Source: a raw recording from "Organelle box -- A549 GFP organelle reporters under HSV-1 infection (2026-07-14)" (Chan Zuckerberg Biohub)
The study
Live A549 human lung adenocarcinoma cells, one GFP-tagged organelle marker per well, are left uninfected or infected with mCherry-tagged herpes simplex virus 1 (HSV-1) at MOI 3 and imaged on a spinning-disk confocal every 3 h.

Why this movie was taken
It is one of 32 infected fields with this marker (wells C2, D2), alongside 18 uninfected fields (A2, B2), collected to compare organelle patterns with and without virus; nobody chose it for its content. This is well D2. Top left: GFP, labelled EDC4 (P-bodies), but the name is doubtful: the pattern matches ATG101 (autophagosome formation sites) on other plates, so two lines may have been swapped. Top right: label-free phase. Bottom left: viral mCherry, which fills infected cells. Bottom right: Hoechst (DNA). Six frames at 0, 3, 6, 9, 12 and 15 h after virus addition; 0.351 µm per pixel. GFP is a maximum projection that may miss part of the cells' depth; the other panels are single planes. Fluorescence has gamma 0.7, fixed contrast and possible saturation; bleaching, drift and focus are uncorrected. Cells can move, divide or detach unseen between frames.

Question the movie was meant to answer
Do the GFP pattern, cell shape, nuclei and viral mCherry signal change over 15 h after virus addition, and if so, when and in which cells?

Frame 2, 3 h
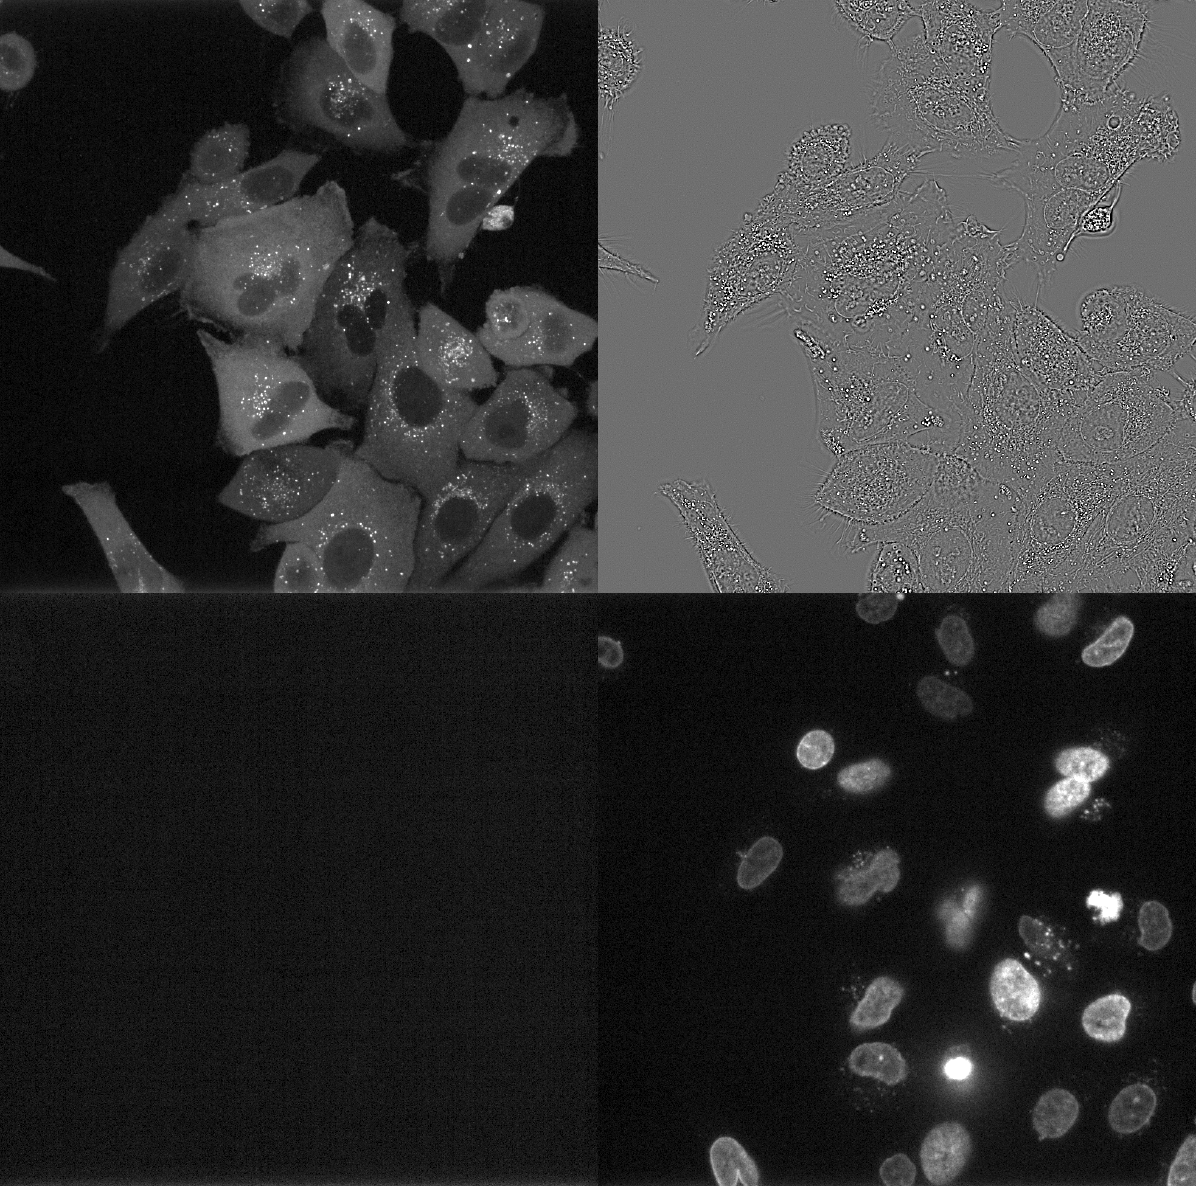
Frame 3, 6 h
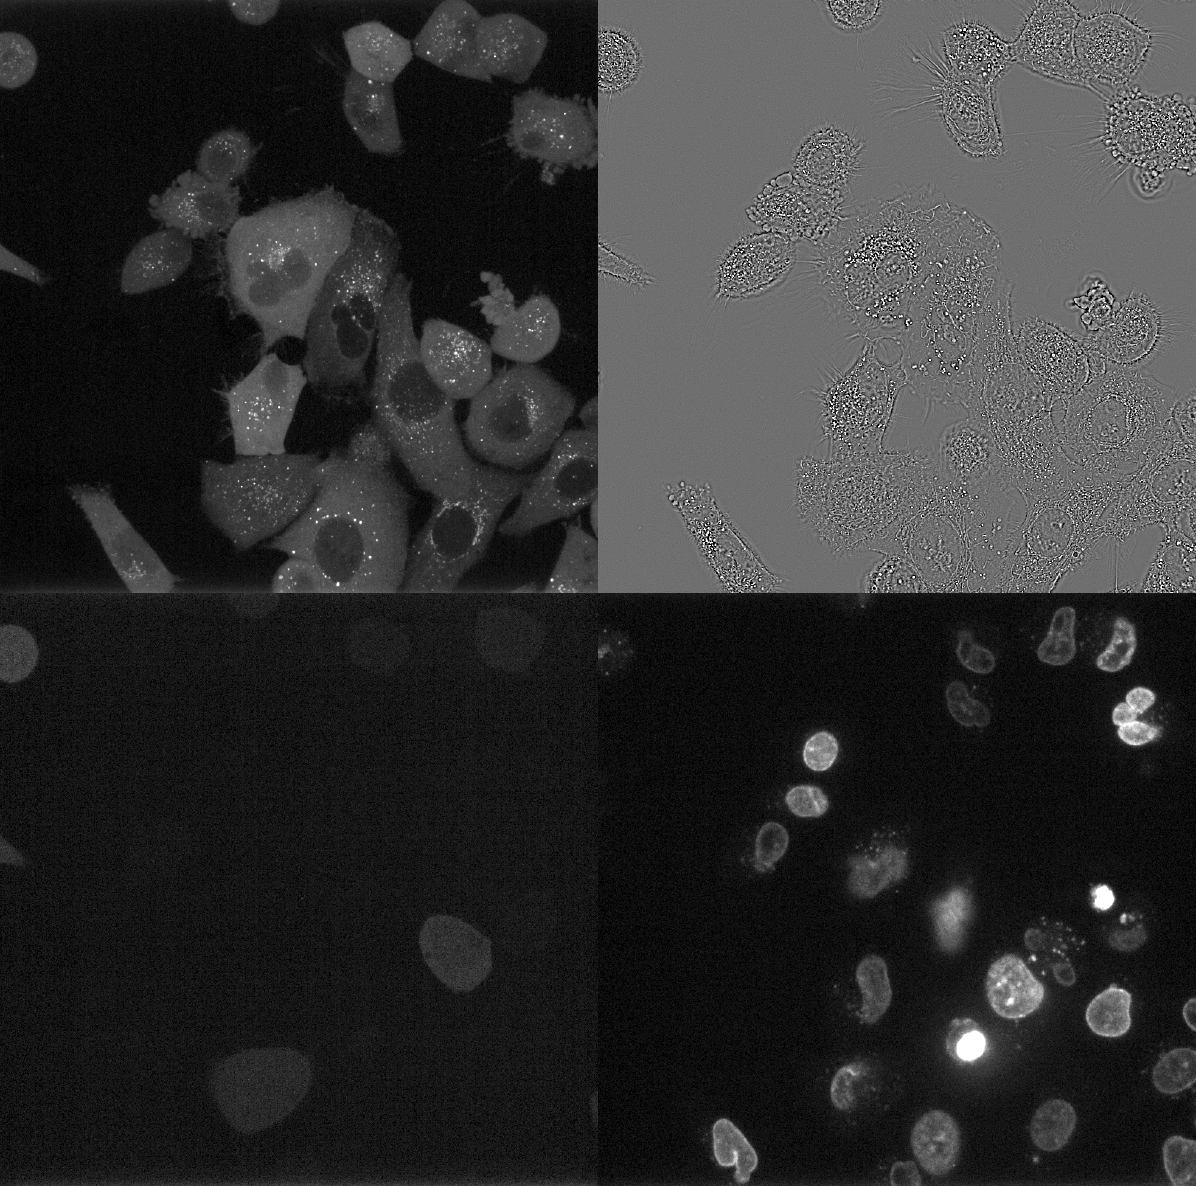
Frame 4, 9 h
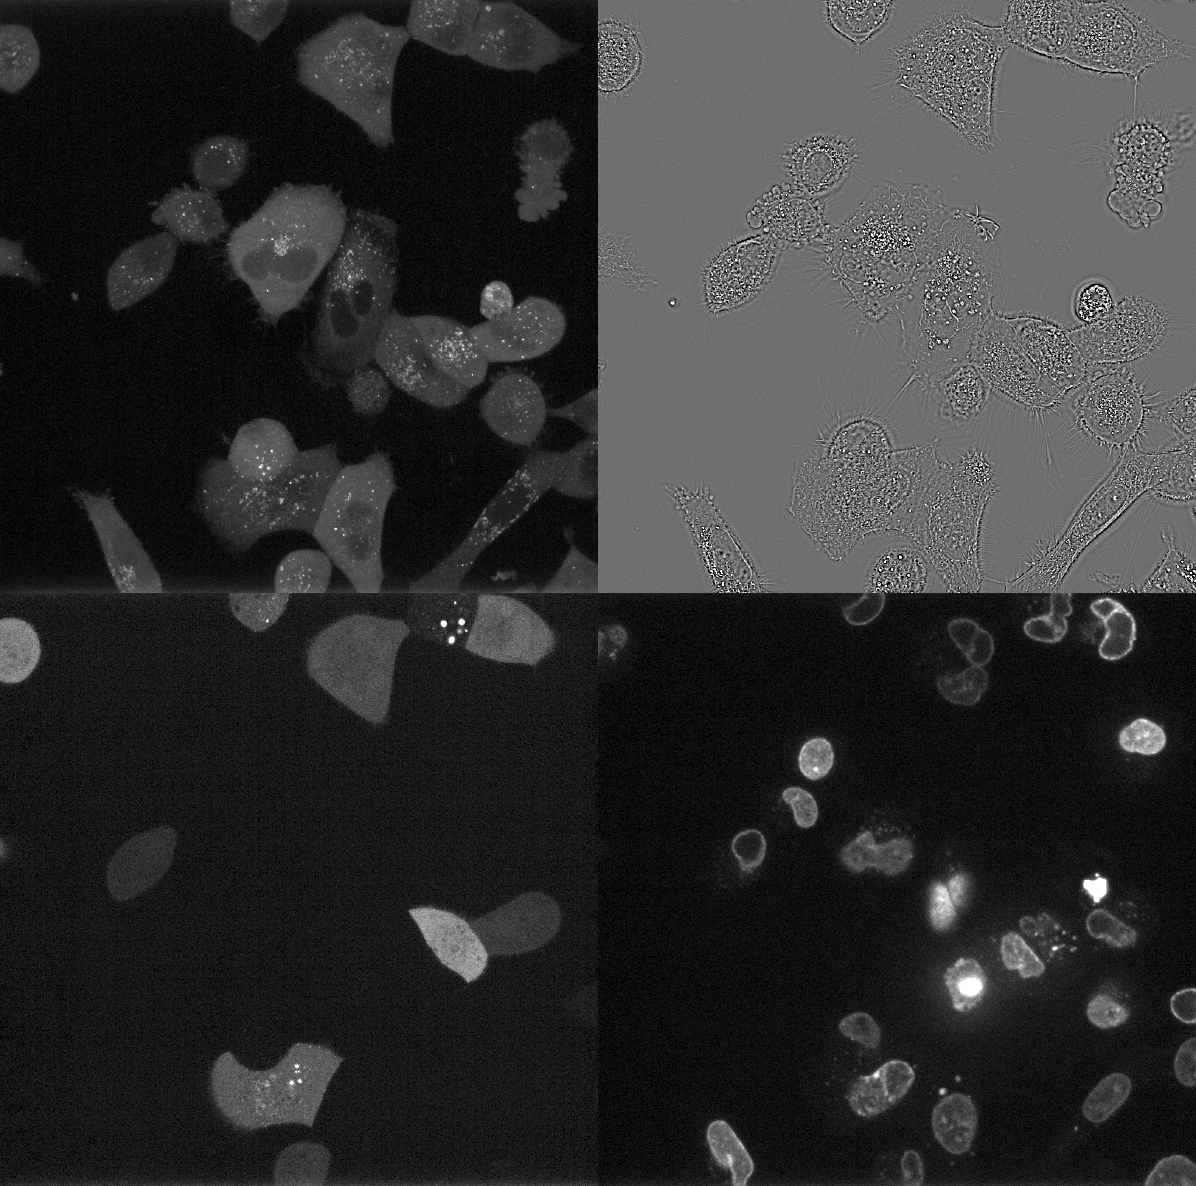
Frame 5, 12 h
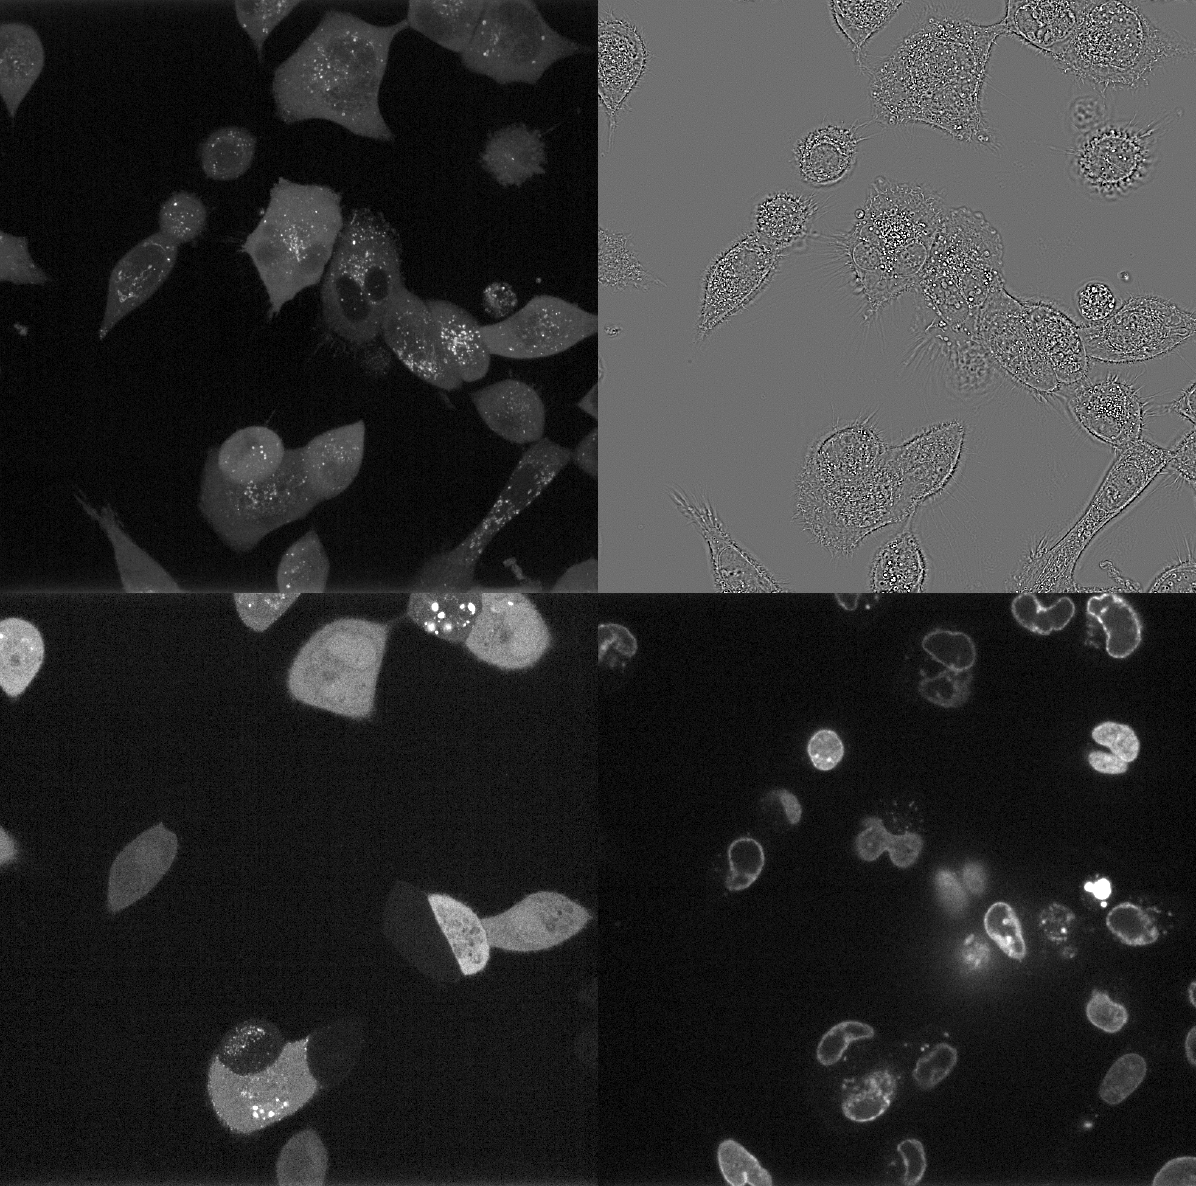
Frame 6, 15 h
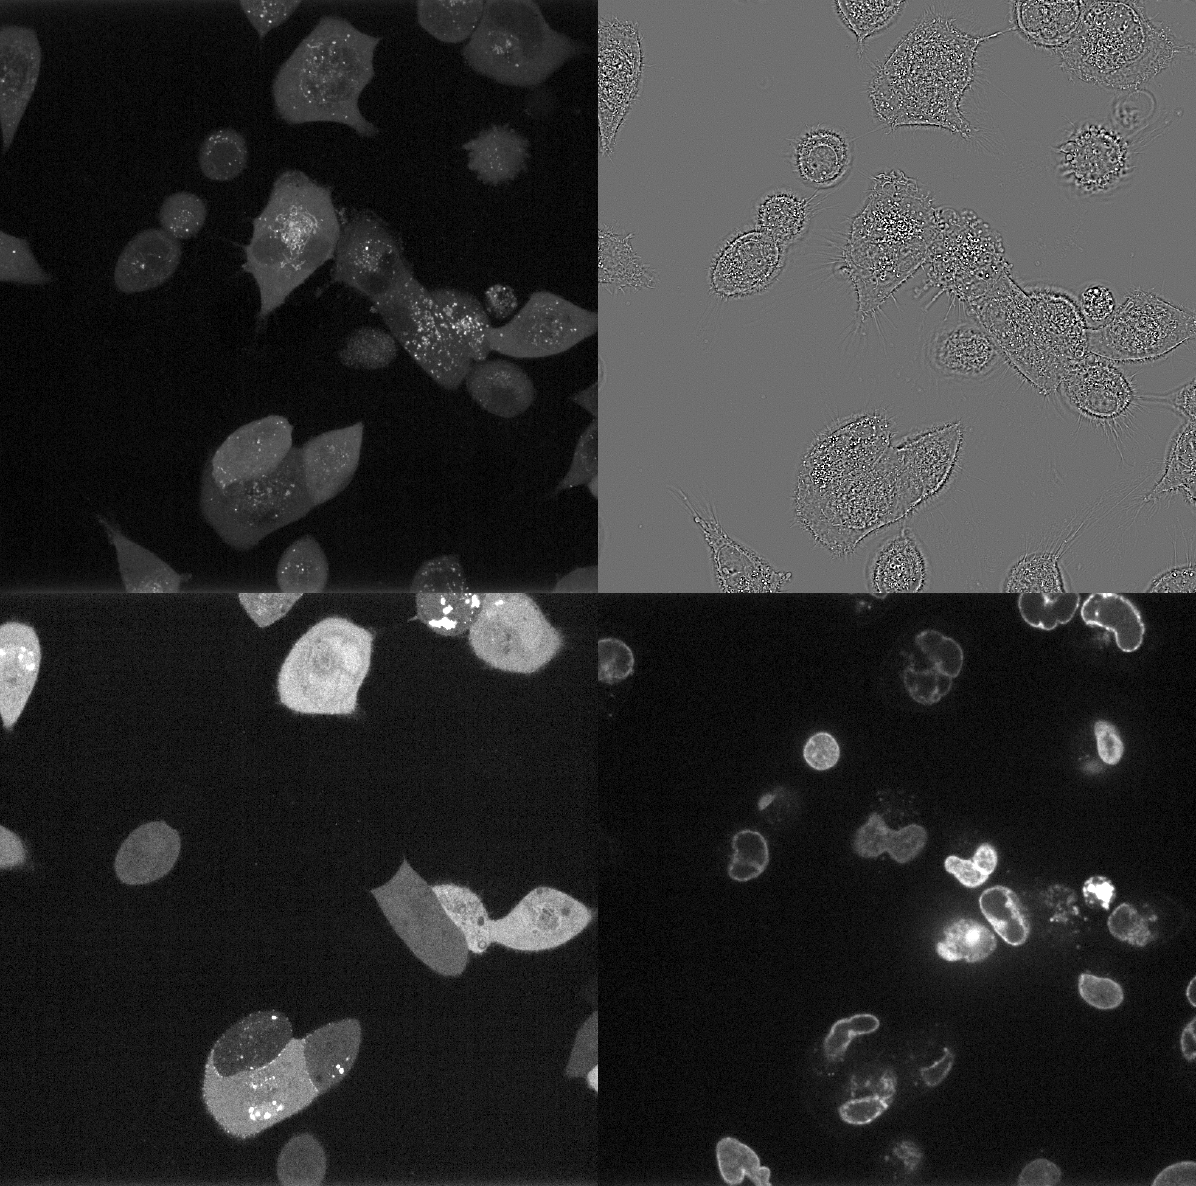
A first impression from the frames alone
Large mCherry foci build up in a cell with little diffuse reporter. Seen: at 9 h this cell contains several very bright mCherry foci against dim diffuse signal, while both neighbours are diffusely bright without comparable foci. The foci increase in number or size through 15 h. Established: a freely soluble reporter should fill the cell, so concentrated foci imply a compartment or aggregate. Inference: acid-stable mCherry may be collecting in lysosomes after uptake of neighbour material, or the cell may be degrading its own viral protein, or aggregating it. The first option would make the foci a record of uptake and not of the cell's own expression.

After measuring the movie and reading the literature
Viral mCherry foci sit inside an infected nucleus
The bright red spots that build up in one herpes-infected cell lie within the outline of its own virus-altered nucleus, so they look more like clumps of tagged viral protein made there than like material swallowed from neighbouring cells, although this was not tested directly.

The spots are real, but mostly in the wrong place for the proposed story. In the one cell described, nothing is seen at 6 h; at 9 h there are six bright mCherry foci, at 12 h ten, and at 15 h fewer, larger, partly merged lumps. At 9 h its diffuse signal is three to five times lower than its neighbours'; it then rises about fivefold but stays lower.

Hoechst gives the location. At 9 and 12 h, 99% of focus intensity lies within the nuclear outline, and that nucleus has the hollow, rim-lined chromatin of productive HSV-1 infection. At 15 h this falls to 64%, because a large lump straddles the rim. Lysosomes holding swallowed mCherry should be cytoplasmic, and the cell, being infected, needs no donor.

Foci recur in 3 of 3 other infected fields and in 0 of 2 uninfected ones. In the last frames of the four infected fields, 90 of 131 large foci are nuclear against 48 expected by area. The pattern is not universal: only 28 of 48 cell territories with large foci hold most of that signal in the nucleus. Some exceptions are cell borders caught by the detector, but some foci are cytoplasmic and their nature is untested. Focus-bearing nuclei are not clearly dimmer or next to brighter cells, and 10 of 29 have no brighter surroundings; yet 41 of 81 focus-free nuclei have none, a trend that leans towards the uptake idea. So uptake is unlikely for this cell, not disproved everywhere.

The best explanation is inferred. The virus, or part of the stock, may carry mCherry on a structural protein, most likely capsid protein VP26. Such fusions form large nuclear aggregates within hours, with grainy nuclei and cytoplasmic dots (PMC3432071), and those features occur here. The record neither names the construct nor mentions foci, and no capsid or lysosome stain exists.

Open is why 81 of 110 infected nuclei are smooth. Median expression does not explain it. Age alone does not: both neighbours turned red by 6 h; one has no foci at 15 h, though the other gains one by 12 h. A mixed stock of free-mCherry and capsid-fused genomes could do it; pseudorabies co-infection shows both patterns (PMC3116869), and both reporter types exist for HSV-1 (PMC11915863). A cell-intrinsic switch is possible but unproven.

mCherry is a single plane, so projection did not create the foci; saturation and gamma exaggerate and merge them. The cell is cut by the frame edge, frames are 3 h apart, and nuclei within a field are not independent. For users of the archive: mCherry here is not purely a volume filler, and nuclear foci should not be read as uptake.

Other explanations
1. Uptake of neighbour mCherry into lysosomes (first reader's leading option): about 0.05 for the target cell; not excluded for non-nuclear foci elsewhere. Against: nuclear position; the cell is infected itself; 10 of 29 focus-positive nuclei have no brighter surroundings; neighbour signal does not differ (medians 88 and 78, p = 0.8). For: relative to their own diffuse signal, focus-positive nuclei less often match or exceed their surroundings (10 of 29, against 41 of 81 focus-negative; 5 of 18, against 46 of 92 at a stricter cut), a trend in the rival's favour that I did not test formally; single planes cannot exclude a vesicle in a nuclear fold.
2. Degradation of the cell's own viral protein in autophagosomes or lysosomes: about 0.05. Against: nuclear position, no GFP enrichment at foci, though the GFP marker is doubtful. For: the 15 h lump partly outside the nuclear outline.
3. Aggregation of free mCherry in the nucleus: about 0.2. Against: the brighter left neighbour stays smooth to 15 h. For: the record describes a filling reporter.
4. A fusion to another virion or replication protein: cannot be separated from VP26 here.
5. Foci mark older infection: not the simple cause. Both neighbours were mCherry-positive at 6 h (4.6 and 7.1 above background; target region 2.0). One (left) still has no foci at 15 h, but the other gains one focus by 12 h, so age may contribute. Two neighbours only.
6. Optical artefact or cross-talk: rejected.

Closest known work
Nearest: PMC3432071 (opened). HSV-1 with fluorescent VP26 forms large nuclear aggregates. Nuclei were classed as none, single, grainy or aggregate; with a GFP-VP26 gD-mRFP strain 25% of nuclei had aggregates at 6 h and 70% by 10 h; HeLa and RPE were worse than Vero. mRFP-VP26 formed fewer and later aggregates. Same: large nuclear foci, hours, grainy nuclei, cytoplasmic dots, only part of the cells. Differs: fixed cells and a known fusion; here live A549, unconfirmed fusion, many purely diffuse cells.
PMC8673650 (passages opened): VP26-mCherry and Hoechst, live spinning disk in Vero; capsids in chromatin-poor nuclear space, not large lumps.
PMC2913958 (passages opened): GFP-UL35 HSV-1 gives punctate nuclear fluorescence, and capsid aggregation in human lung fibroblasts.
PMC3116869 (passages opened): pseudorabies virus; co-infection shows nuclear VP26-mRFP puncta and separate cell-filling reporters. A model for two patterns from mixed virus; different virus, deliberate mixing.
PMC11915863 (passages opened): uses HSV-1 with free mCherry and with mCherry-VP26; does not address mixed patterns.
PMC7948757, PMC5977213 (abstracts only): reporter staging and recombination; no such foci in the abstracts.
Left as new: only the live sequence in A549 and the coexistence of focus-bearing and smooth infected cells under one nominal reporter virus.

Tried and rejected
The first focus detector marked cell edges and noise, found 'foci' in uninfected fields and showed no nuclear enrichment; discarded. The top-hat detector gives 0 in uninfected fields and finds the visible foci, but still marks some bright borders, which lowers nuclear fractions and inflates rim counts. A check failed on a code error and was rerun as a check. Nuclear masks merge or split lobed nuclei, so counts are approximate. 'Focus cells are diffuse-poor' as a general rule: not supported (medians 63 and 70, p = 0.27; 52 and 70 at the strictest focus cut). Panel misregistration of 4-8 px: the best-scoring shifts do not raise containment above 0.97, from 0.95-0.96 unshifted, at 9 and 12 h; 15 h containment stays at or below 0.58 whichever shift.

